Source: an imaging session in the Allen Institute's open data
# A motor cortex neuron keeps its pace while its rewards come and go

For a few minutes this mouse seemed to have mastered one of its own neurons. The cell's fluorescence drew a water spout towards the mouth, and the mouse won 18 of 19 trials, two in under two seconds. Then it won only 4 of the last 20. Through the winning streak and the collapse, the neuron produced about five bursts of activity a minute. What had changed was the baseline of the whole recording, which crept upwards and then dropped.

The session is thus an unplanned experiment on what a cortical cell does when the same activity first pays well and then barely pays. It also shows what did organise this patch of cortex. The cells brightened together while the mouse waited and licked for water, and dimmed within a second of its arrival, just as licking was fastest.

## The circuit and the task

Layer 2/3 of motor cortex combines sensory input with signals from other cortical areas and feeds the deeper neurons that command movement. A brain-computer interface bypasses that output by attaching reward directly to one chosen cell, the conditioned neuron. In other work with this task, mice raised that neuron's activity about 2.2-fold within 40 trials, while most surrounding cells changed little (Daie and colleagues, 2026 preprint, PMC12991118).

Here a five-month-old male mouse was imaged 125 µm deep in primary motor cortex, at 19 frames per second, for 120 complete trials over 23 minutes. Its earlier training is not recorded. Each trial began with withdrawal of the spout and a tone. Whenever the conditioned neuron's fluorescence exceeded a fixed threshold, the spout could step forward, about 0.1 to 0.5 s later. Nine steps within ten seconds brought it to the reward position, where a lick released water. The mouse earned 82 rewards. On 79 of those trials it was already licking before the spout arrived, and the first touch came a median of 1.1 s before water.

The mouse carried the red calcium indicator jRGECO1a, expressed in cortical neurons. It also had genetic access to its noradrenaline neurons, and a virus had been injected near their main source, the locus coeruleus. The records do not say which colour channel supplied the traces, and the listed laser wavelength, 920 nm, better suits a green indicator. I treat them as cortical neurons, because 14 of the 19 monitored regions were roughly the size of whole or partial cell bodies (25 to 121 µm²), but noradrenergic axons cannot be ruled out. The other five regions were tiny and almost all noise. "Neighbours" below means the 13 larger regions other than the conditioned neuron.

Signals are in raw detector counts, since the true dark level is unknown. For scale, a typical burst in the conditioned neuron was 6 counts high. Values after ± are standard errors across trials.

## 1. The conditioned neuron held steady through success and failure

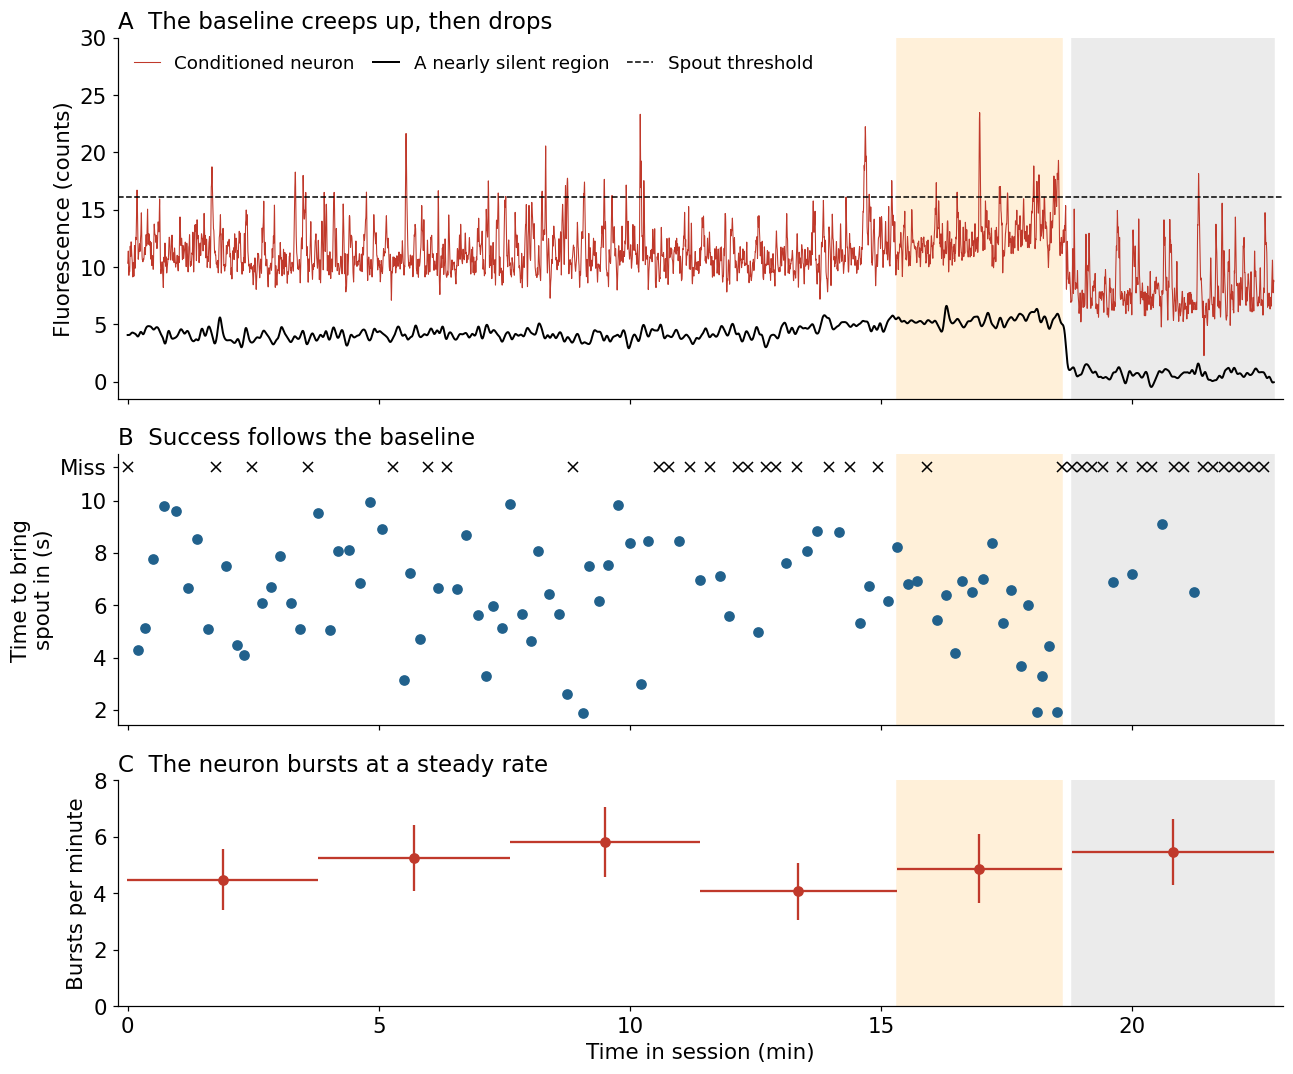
The conditioned neuron produced 115 bursts, meaning sustained rises of at least 4 counts above its local baseline. Simulated noise produced none. A typical burst lasted 1.1 s at half height. The rate was 4.5 per minute in the first 20 trials, 4.9 in the winning streak (trials 81 to 99, orange in the figure) and 5.5 in the collapse (trials 101 to 120, grey). Average activity above baseline in those three periods was 0.98, 1.02 and 1.14 counts.

Success varied far more. The mouse won 49 of the first 60 trials, 11 of the next 20, then 18 of 19, then 4 of 20. During the streak all 19 regions grew brighter, by a median of 1.8 counts in its last minute. In trial 100 all 19 dropped within a fraction of a second, by 4.1 to 6.1 counts, and stayed down. Neither change scaled with a region's brightness (both correlations −0.10). A dim, nearly silent region rose by 1.5 counts and fell by 4.4.

Neural activity would hardly shift bright and dim regions by the same amount. The likely cause is an added background, such as stray light or a detector offset. The case is strong for the sudden drop and weaker for the slow rise, which could include a real increase in activity throughout the tissue.

Two observations leave room for some learning. The neuron's larger bursts, of at least 5 counts, rose from 2.6 per minute in the first 20 trials to 4.8 in trials 41 to 60. They then ran at 3.3 in the streak and 4.5 in the collapse, a spread that chance could produce. The neuron also gained 0.6 ± 0.2 counts on its neighbours between the first and last 20 trials before the drop. However, four other cells drifted as far or further, upwards or downwards. A small gain is possible, but there was no sign of a lasting doubling.

Nor did the neuron give up when rewards became scarce. Four lean minutes brought neither a clear decline nor a clear compensating increase. One reading is that its bursts belonged to ongoing behaviour and had never come under the control of reward. Four minutes may also be too short to tell.

## 2. The neuron shared control of the spout with noise

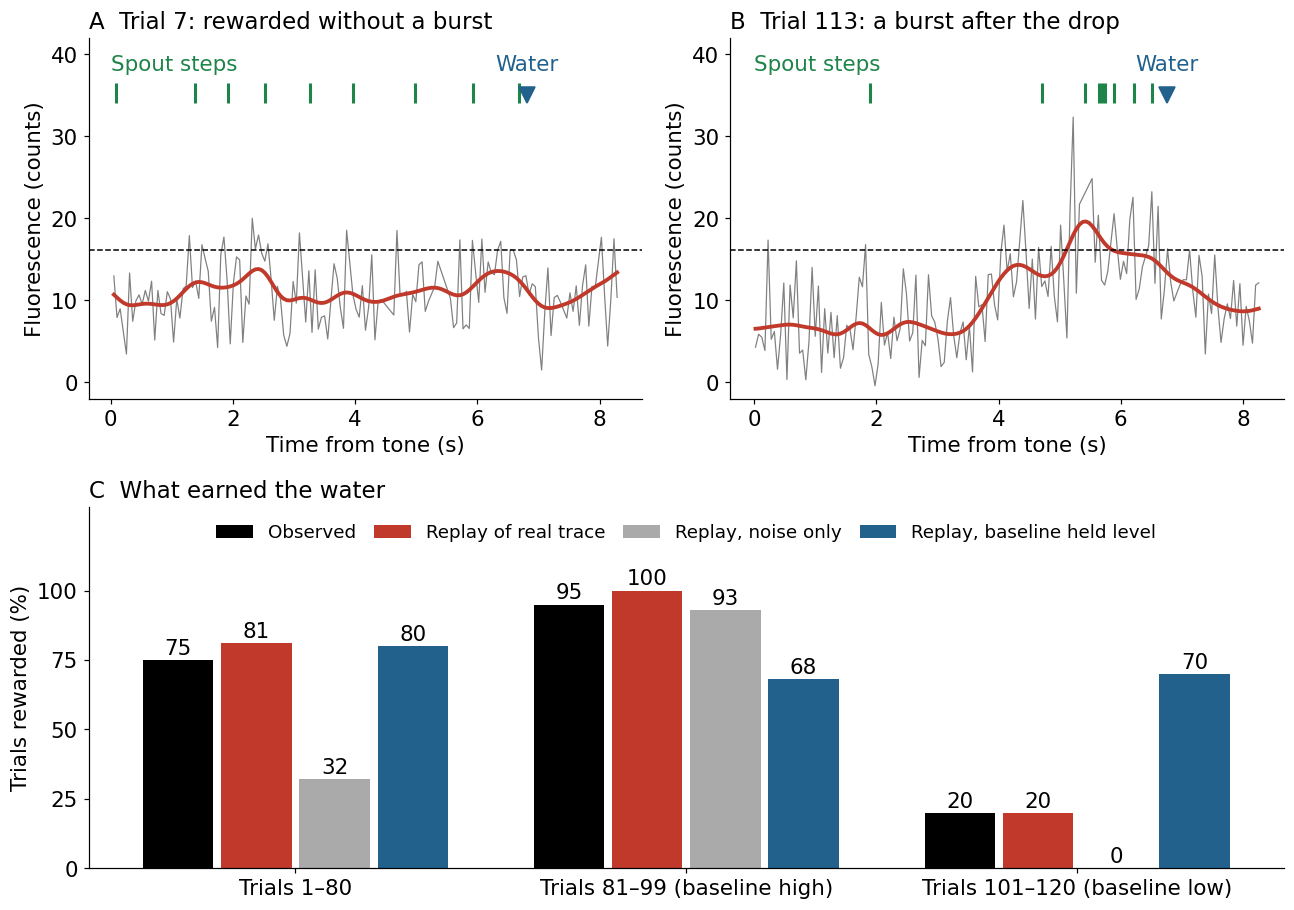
The threshold lay only 5.8 counts above the neuron's usual baseline, and single frames fluctuated with a standard deviation of 3.8 counts. Only 18% of the frame-by-frame variance was slow enough to be a calcium signal. Noise could therefore nudge the spout forward while the cell did little, as in panel A, where grey is the raw signal and red its smoothed form. Of the 78 rewards before the drop, 25 came without any burst.

A replay of the spout's stepping rule shows how much this mattered. Given the real trace, it reproduced 114 of the 120 outcomes. Given only the resting level plus random noise, it still won 32% of the first 80 trials, against the mouse's 75%. With real pre-trial frames as the noise, which may include a little activity, it won about half. The neuron thus made a real contribution for most of the session.

During the streak, noise on the raised baseline won 93% of trials unaided. After the drop it won none, and each of the four remaining rewards came with a burst. With the neuron's baseline held level throughout, its real activity would have won 80%, 68% and 70% of trials in the three periods of panel C. Removing only the drift it shared with its neighbours gives 82%, 84% and 95%. Either way the collapse largely disappears.

This offers a plausible reason for the lack of clear learning. Reward can strengthen a pattern of activity only if it follows that pattern more often than it follows others. Here the spout often crept in regardless. Only 29% of its steps fell in the last second of approach, whereas in the published task most of the movement came in that second, driven by bursts. That a weak link between bursts and water prevented learning is a guess, which one session cannot test.

## 3. No cell had a clear response to the start of a trial

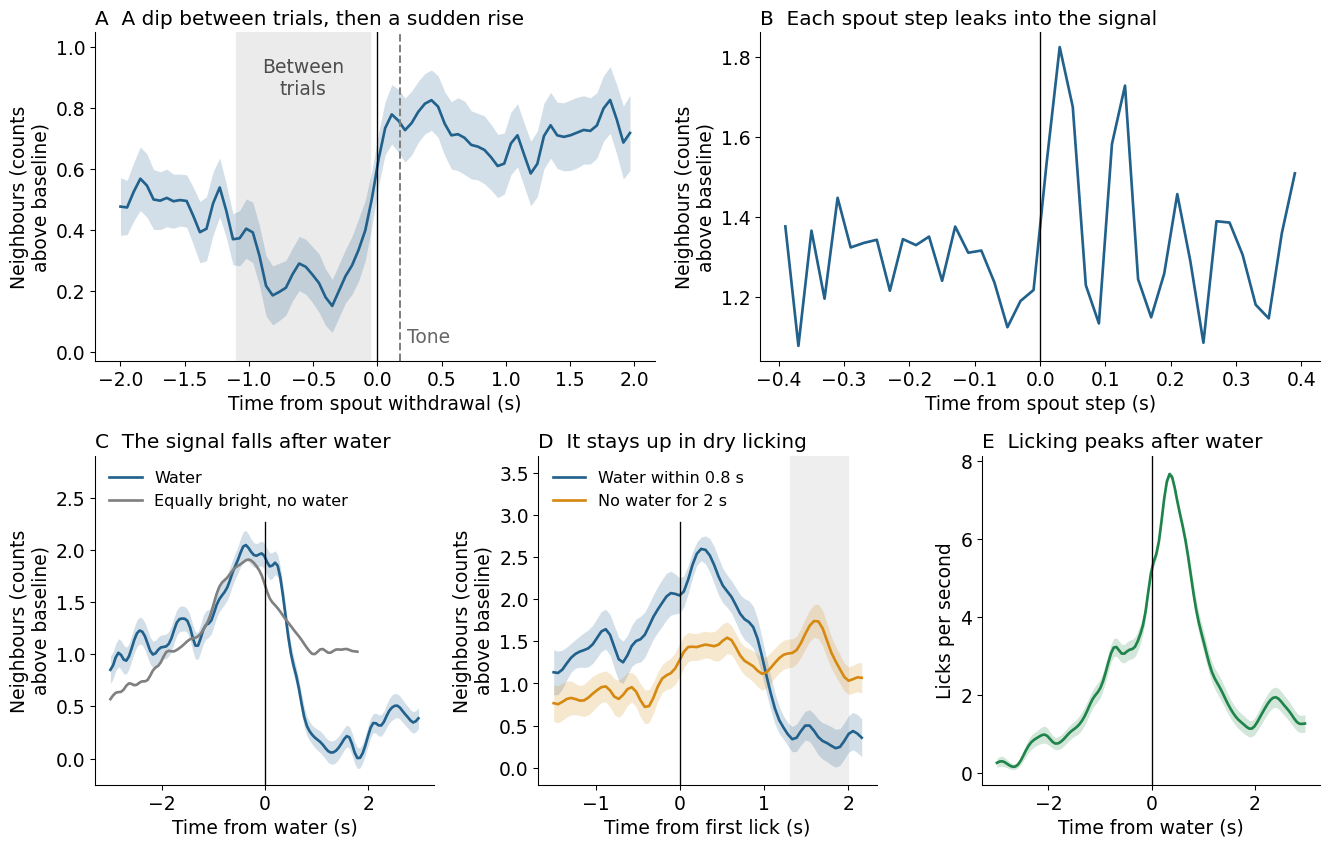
At the start of a trial the neighbours rose by 0.48 ± 0.09 counts and stayed up (panel A). This looks like an alerting response, but much of it probably came from the apparatus. The rise was already under way as the spout began to withdraw, and complete before the tone 0.18 s later, too early for a response to either. Within error it was the same size in all 14 larger regions, including the conditioned neuron and the nearly silent one. Nearly half of it merely undid a dip of 0.21 ± 0.07 counts in the one-second pause between trials.

The apparatus did leak into the signal. Each step of the spout brought two blips of about 0.5 counts, each lasting roughly one frame (panel B). They were too brief for calcium and were probably stray light or electrical pickup. A small real response may lie beneath, since the neighbours began each trial 0.25 ± 0.10 counts above where they had ended the last. In the published task many neurons responded to the starting tone, but here none stood out.

The conditioned neuron was only slightly more active when activity counted. Its real trace won 84 of the first 99 trials in replay, against an average of 77 when slid to random positions in time (p = 0.01). With the blips and the dip discounted it won 83 against 77, a margin that chance could give (p = 0.07). Any real advantage could come simply from the cell's quiet spell after water, when activity earns nothing.

## 4. The cells quietened after water, while licking continued

The largest task-related change came with reward (panel C). The neighbours climbed to 1.83 counts above baseline in the second before water. Between 0.8 and 1.8 s afterwards they stood at 0.14, about their level between trials. All 14 larger regions fell significantly, and the neighbours' average fell on 78 of 82 rewarded trials. The fall was half complete 0.52 s after water (95% interval 0.46 to 0.67 s). It was the same size, 1.7 counts, for the first and second halves of the rewards, and the spout's blips explained only a tenth of it.

Some fall is guaranteed, because rewards are triggered at moments of high fluorescence. Equally bright moments without water were followed by a fall of 0.8 counts, nearly half the real one, but they left the neighbours a full count above baseline. When time ran out on the 38 misses, the neighbours fell by just 0.3 ± 0.1 counts, though from a level less than half as high.

The cells were not simply following the tongue. Licking peaked at 7.7 licks per second, 0.36 s after water, as the signal was starting to plunge (panel E). Trials with early and late water give a closer comparison (panel D). Between 1.3 and 2 s after the first lick, the neighbours stood at 0.35 counts if water had come promptly (27 trials) and at 1.43 if the mouse was still waiting (28 trials; p < 0.001). Lick rates were similar, at 3.3 and 2.8 per second, and dry licking kept the signal up even while the spout stood still. The conditioned neuron did not show this difference (1.70 against 1.44), though its prompt-water trials were by their nature those in which it was most active. Licking did matter somewhat. When the mouse paused after drinking and began a fresh bout, the neighbours rose again by 0.6 ± 0.1 counts.

Brain movement is a serious rival. The tissue shifted by about 1.4 µm sideways and 0.6 µm in depth around reward. Allowing for displacement halved the fall, to 0.87 ± 0.10 counts. The remainder had the same sign in all 14 regions, and the contrast between dry and rewarded licking survived (p = 0.005). One cell seemed actively inhibited by reward, dipping 1.2 counts below its pre-trial level, but its dip all but vanished with the same allowance. The evidence supports a return to rest and gives no good sign of inhibition below it.

The likeliest mechanism is a loss of drive. A mouse straining towards a spout probably moves its forelimbs and trunk, then settles to drink. Cortex concerned with those movements would go quiet while the tongue kept working. Body movements were not available, so this remains an interpretation, and a signal of reward expectation would look much the same.

## 5. One shared fluctuation dominated the field

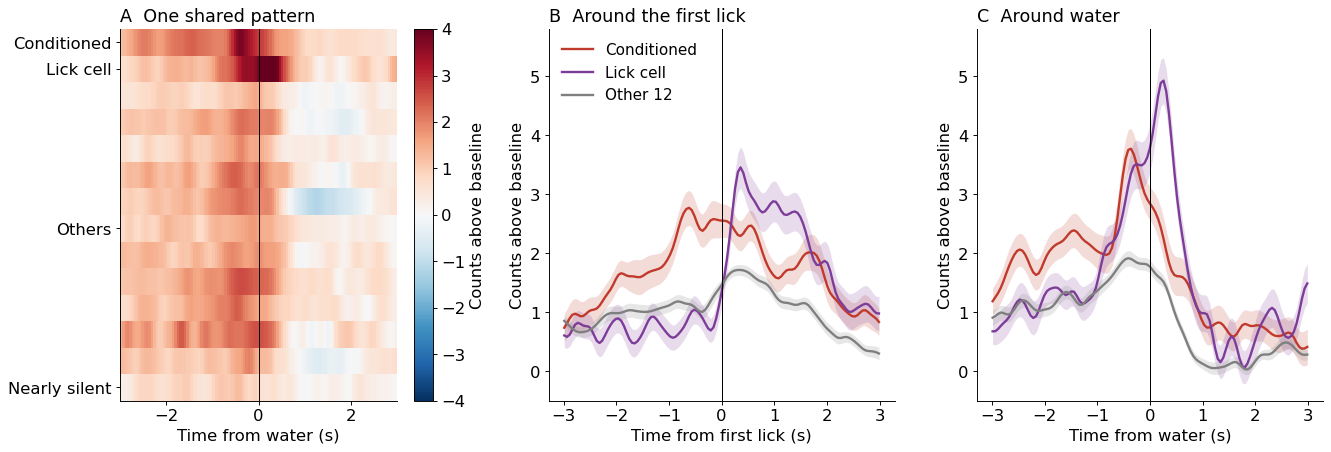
The regions mostly rose and fell together (panel A). Among the 13 with measurable activity, every pair was positively correlated. The median correlation of their smoothed traces was 0.30, or 0.63 after discounting frame noise. A single pattern, with all cells moving in the same direction, carried 61% of the slow variance, and the next carried 12%. No opposing group of cells appeared.

The shared fluctuation was more than a common response to the task. It persisted during stretches without licking, where the smoothed correlation was 0.27. With trial events, licks and displacement accounted for, the noise-free correlation was still 0.49. No two regions behaved like duplicates of one cell, since their frame noise was nearly independent.

The conditioned neuron was part of this crowd. Its neighbours accounted for 43% of its slow variance, and they were above their average during 91% of its bursts. The mouse could therefore have moved the spout by entering a generally active state, without singling out one cell.

Movement-related activity is known to be widespread in the mouse brain (PMC12779545), and noradrenergic and cholinergic axons carry a common arousal signal across cortex (PMC10238096). Either could supply the shared drive. In this session, displacement alone predicted 27% of the variance in the neighbours' average on held-out data. That could reflect optical artefact, or real activity accompanying the movements that shift the brain.

Much of the shared signal may also come from neuropil, the mesh of axons and dendrites around each cell body. Even the nearly silent region fell by 1.0 count after water, and the five tiny regions fell by 1.9 on average, as much as the cells. These correlations describe the tissue, and probably overstate how closely individual neurons fire together.

## 6. One neighbour followed licking into the first mouthful

One cell stood apart (panels B and C). It stayed near rest while the conditioned neuron was bringing the spout in, then rose by 2.0 counts at the first lick. That was about twice the rise of the next cell, and it ranked first in both odd and even trials. It was also the most independent of the 13 active cells, sharing only 30% of its slow variance with the rest.

As water arrived, it was the only one of the 14 larger regions to brighten further, by 1.5 ± 0.4 counts, while the others had begun to fall. It peaked 0.26 s after water, close to the peak of licking, and was back at rest about a second after water. Both responses survived allowance for displacement, at 1.4 and 1.3 counts. A uniform background could not produce such a private time course.

The field therefore held a short sequence. The conditioned neuron peaked 0.36 s before water, as the task's design requires, and this neighbour peaked about 0.6 s later. The neighbour probably receives input related to the tongue or jaw, or to touch at the mouth, since it rose again, by 1.3 ± 0.4 counts, when licking resumed after drinking. On the 15 missed trials with licking, its response was smaller and uncertain (0.9 ± 0.6 counts), so a contribution from reward expectation is possible.

## What this session adds

In this one mouse, a small hand-picked group of cells followed the cycle of waiting, licking and drinking, mostly in unison and with one clear specialist. The conditioned neuron took part in that cycle, and its bursts helped to earn water. Its output changed little while the success rate swung from 95% to 20%. My guess is that the mouse relied on a general state of effort that it already had, and that with noise supplying so many of the spout's steps, reward gave the circuit little reason to favour this cell over its neighbours.

